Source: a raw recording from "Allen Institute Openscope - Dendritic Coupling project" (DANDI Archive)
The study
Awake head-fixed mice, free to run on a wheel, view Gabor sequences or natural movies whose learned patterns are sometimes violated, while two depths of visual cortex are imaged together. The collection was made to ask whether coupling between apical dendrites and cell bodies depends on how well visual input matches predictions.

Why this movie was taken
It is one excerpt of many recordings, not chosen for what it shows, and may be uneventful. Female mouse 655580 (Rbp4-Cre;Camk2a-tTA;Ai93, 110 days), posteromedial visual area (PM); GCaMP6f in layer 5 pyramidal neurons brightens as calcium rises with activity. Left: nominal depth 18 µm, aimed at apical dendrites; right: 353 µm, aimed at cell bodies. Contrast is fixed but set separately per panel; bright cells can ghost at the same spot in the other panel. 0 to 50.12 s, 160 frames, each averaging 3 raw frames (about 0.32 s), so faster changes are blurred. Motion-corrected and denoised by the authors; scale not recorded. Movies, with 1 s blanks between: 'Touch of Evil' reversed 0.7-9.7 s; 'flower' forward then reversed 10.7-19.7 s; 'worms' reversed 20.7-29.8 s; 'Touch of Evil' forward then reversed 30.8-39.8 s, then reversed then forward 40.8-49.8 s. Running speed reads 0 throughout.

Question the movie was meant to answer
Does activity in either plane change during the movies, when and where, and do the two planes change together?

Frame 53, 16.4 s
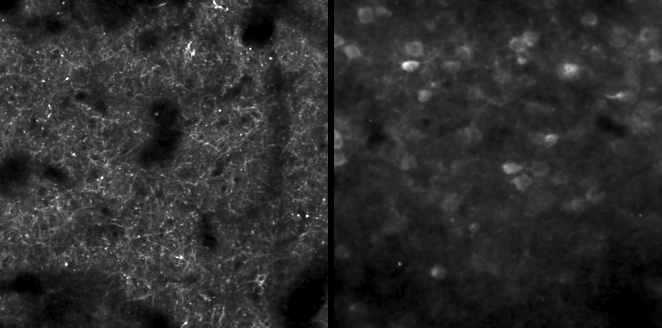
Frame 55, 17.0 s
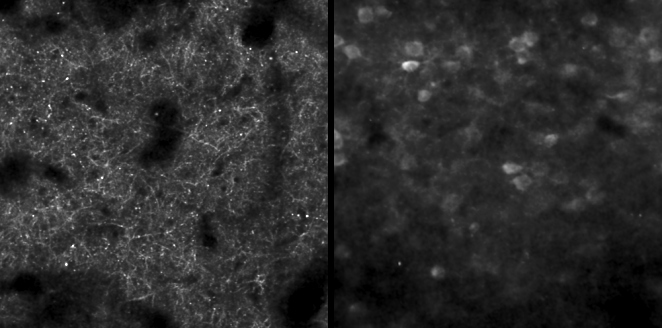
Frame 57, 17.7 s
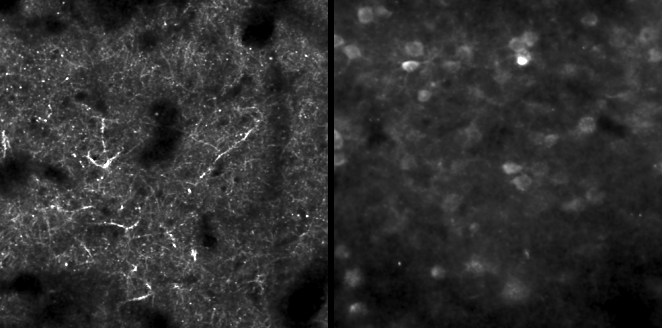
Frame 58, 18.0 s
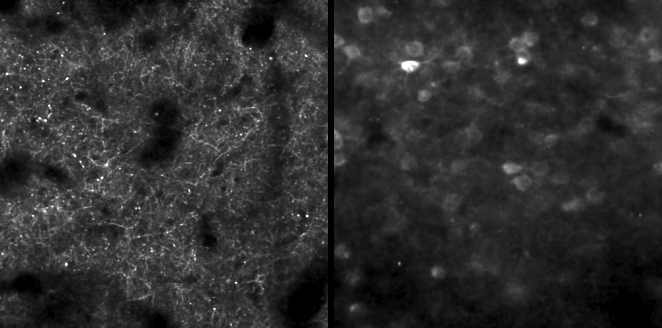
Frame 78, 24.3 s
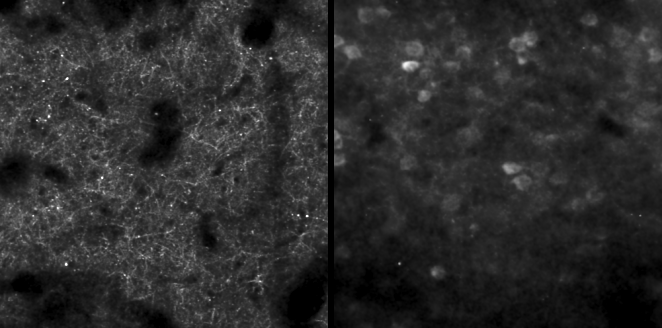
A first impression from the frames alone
One deep ensemble seems to recur three times, but a large tuft event joins it only the third time. Seen: the compact spot, the inward soma, the lower-right small soma and the left-edge soma are all raised around 11-12.6 s (edge soma peaking at 12.0 s, per the notes), again at 21.1-21.4 s, and again at 47.0-47.9 s. The first two episodes fall soon after the onsets of 'flower' and 'worms' with no large tuft event. The third falls about 6-7 s into a clip, with many tuft segments bright. The notes describe these members separately and do not recognise the group. Inference: a fixed layer 5 subnetwork may be recruited with or without broad tuft engagement, which bears directly on variable coupling. Chance overlap among a few frequently active cells is the main alternative.

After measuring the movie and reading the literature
Same few deep cells light up together thrice
In one mouse watching film clips, the same four spots of deep cortical activity lit up together three times in 50 seconds, more than chance predicts, but the burst of bright surface dendrites seen only the third time has not been tied to these cells and may well belong to others.

What cannot be settled comes first. The claim that a fixed subnetwork works with or without its tufts needs whole-session traces, repeats of each clip, pupil data and branches traced to cell bodies. None can be had from this 50 s excerpt.

What is seen is narrower. In the deep plane, four of four named regions brighten in three of three episodes, near 11-12.6, 21.1-21.4 and 47.0-47.9 s. One is a compact spot beside a dim soma. The first episode is loose, spread over about 1.6 s, and disappears if events must exceed 40% of each region's maximum. Three of the four also fire strongly alone, so this is not one signal seen four times.

Chance is an unlikely source. A blind search over forty automatic regions returned these four; their overlap was matched in 59 of 61,037 time-shifted sets. A stricter control, which keeps when the population is active and shuffles only which cell owns each event, matched it in 26 of 25,810; jittering events by a few seconds gave similar answers. Against this, the group's mean correlation is not exceptional among all possible quadruples. A fifth soma joins all three episodes. Shared visual or arousal input would look the same as wiring.

The stimulus link is weak: two of five clip onsets, none of three Touch of Evil onsets, and the third episode is mid-clip.

The tuft contrast is real as seen. Shallow activity is ordinary in the first two episodes and about sixteen times the median in the third. All fourteen largest branches were dark earlier. That does not make them the group's tufts. The soma at (244,204) has its only large event then, one frame from the tuft peak, and other tuft events mostly spare the group, although the spot joins at 9.5 s and the inward cell rises at 27.4 s. Ownership by other cells is the simplest reading, but inferred.

Processing could blur but hardly create this. Averaging three frames hides order below 0.32 s and can make near events look joint; denoising and motion correction (residual 0.1 pixel) act locally and would not synchronise distant cells. Excerpting matters more: 50 s may by luck contain a cluster of joint events.

It did not repeat convincingly in 0 of 5 other movies counted; the V1 movie was marginal. Two members plausibly re-found a day earlier do not fire together. Recurring ensembles are known in layer 2/3, and fading of layer 5 events before the tuft is known in traced cells. This is one small instance in layer 5 of PM.

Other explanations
1. Chance overlap: about 15%. For: three episodes only, post-hoc choice, episode 1 drops out at a stricter threshold, best-quadruple correlation not significant. Against: 59 of 61,037 shifts, 26 of 25,810 owner permutations, both searching all quadruples.
2. Common visual drive at clip onset: about 35% for episodes 1 and 2. For: both within 2 s of onset. Against: only 2 of 5 onsets, none of the 3 Touch of Evil onsets; the spot fires at 9.5 s and 10.7 s, before and at the flower onset; episode 3 is mid-clip. Different clips, each seen once or thrice: untested.
3. Arousal, pupil or eye movement: about 30%, untested; running reads 0. Overlaps with rival 2.
4. Members' own tufts engaged only in episode 3 (variable coupling): about 10-15%, untested without tracing.
5. Processing or optics: under 5%. Motion 0.1 px or less. Same-spot correlation with the shallow panel is 0.16-0.27 but 0.49 for the inward cell, so ghosting there is possible; it cannot explain four distant deep sources.

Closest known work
Nearest opened: PMC8376248 (passages): recurring coactive ensembles in layer 2/3 mouse visual cortex, spontaneous and evoked, tested with circular shifts. Same: a small group recurs. Differs: layer 2/3, long recordings, no tuft plane.
PMC6974354 (passages): layer 5 V1 soma and tuft of the same traced cells; about 40% of somatic events fade before the tuft, almost all tuft events appear in the soma. Same: somatic events without tuft events are expected. Differs: V1, single neurons, no groups.
PMC10860604 (passages): earlier programme, not simultaneous.
Abstracts only: PMC8397750 (sparse episodic V1 responses to repeated movies), PMC10192216 (data descriptor).
Left as new: one instance in layer 5 of PM during movies, viewed with a shallow plane. The search was limited to open-access titles and abstracts.

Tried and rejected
Best-quadruple mean correlation: not significant (0.34), dominated by single shared events. Shallow pixels following the group before episode 3: rank 9 of 32 shifts, a null result, whereas the same measure beat all 32 shifts on the deep plane. Soma at (115,65) as tuft owner: it also fires at 1.6 and 41.3 s while 13 of 14 branches stay at or below 0.07 (one 0.13). Cross-day tracking: field aligned at r 0.71, but the lower-right cell does not match securely and the edge cell leaves the frame. Higher event thresholds remove episode 1.

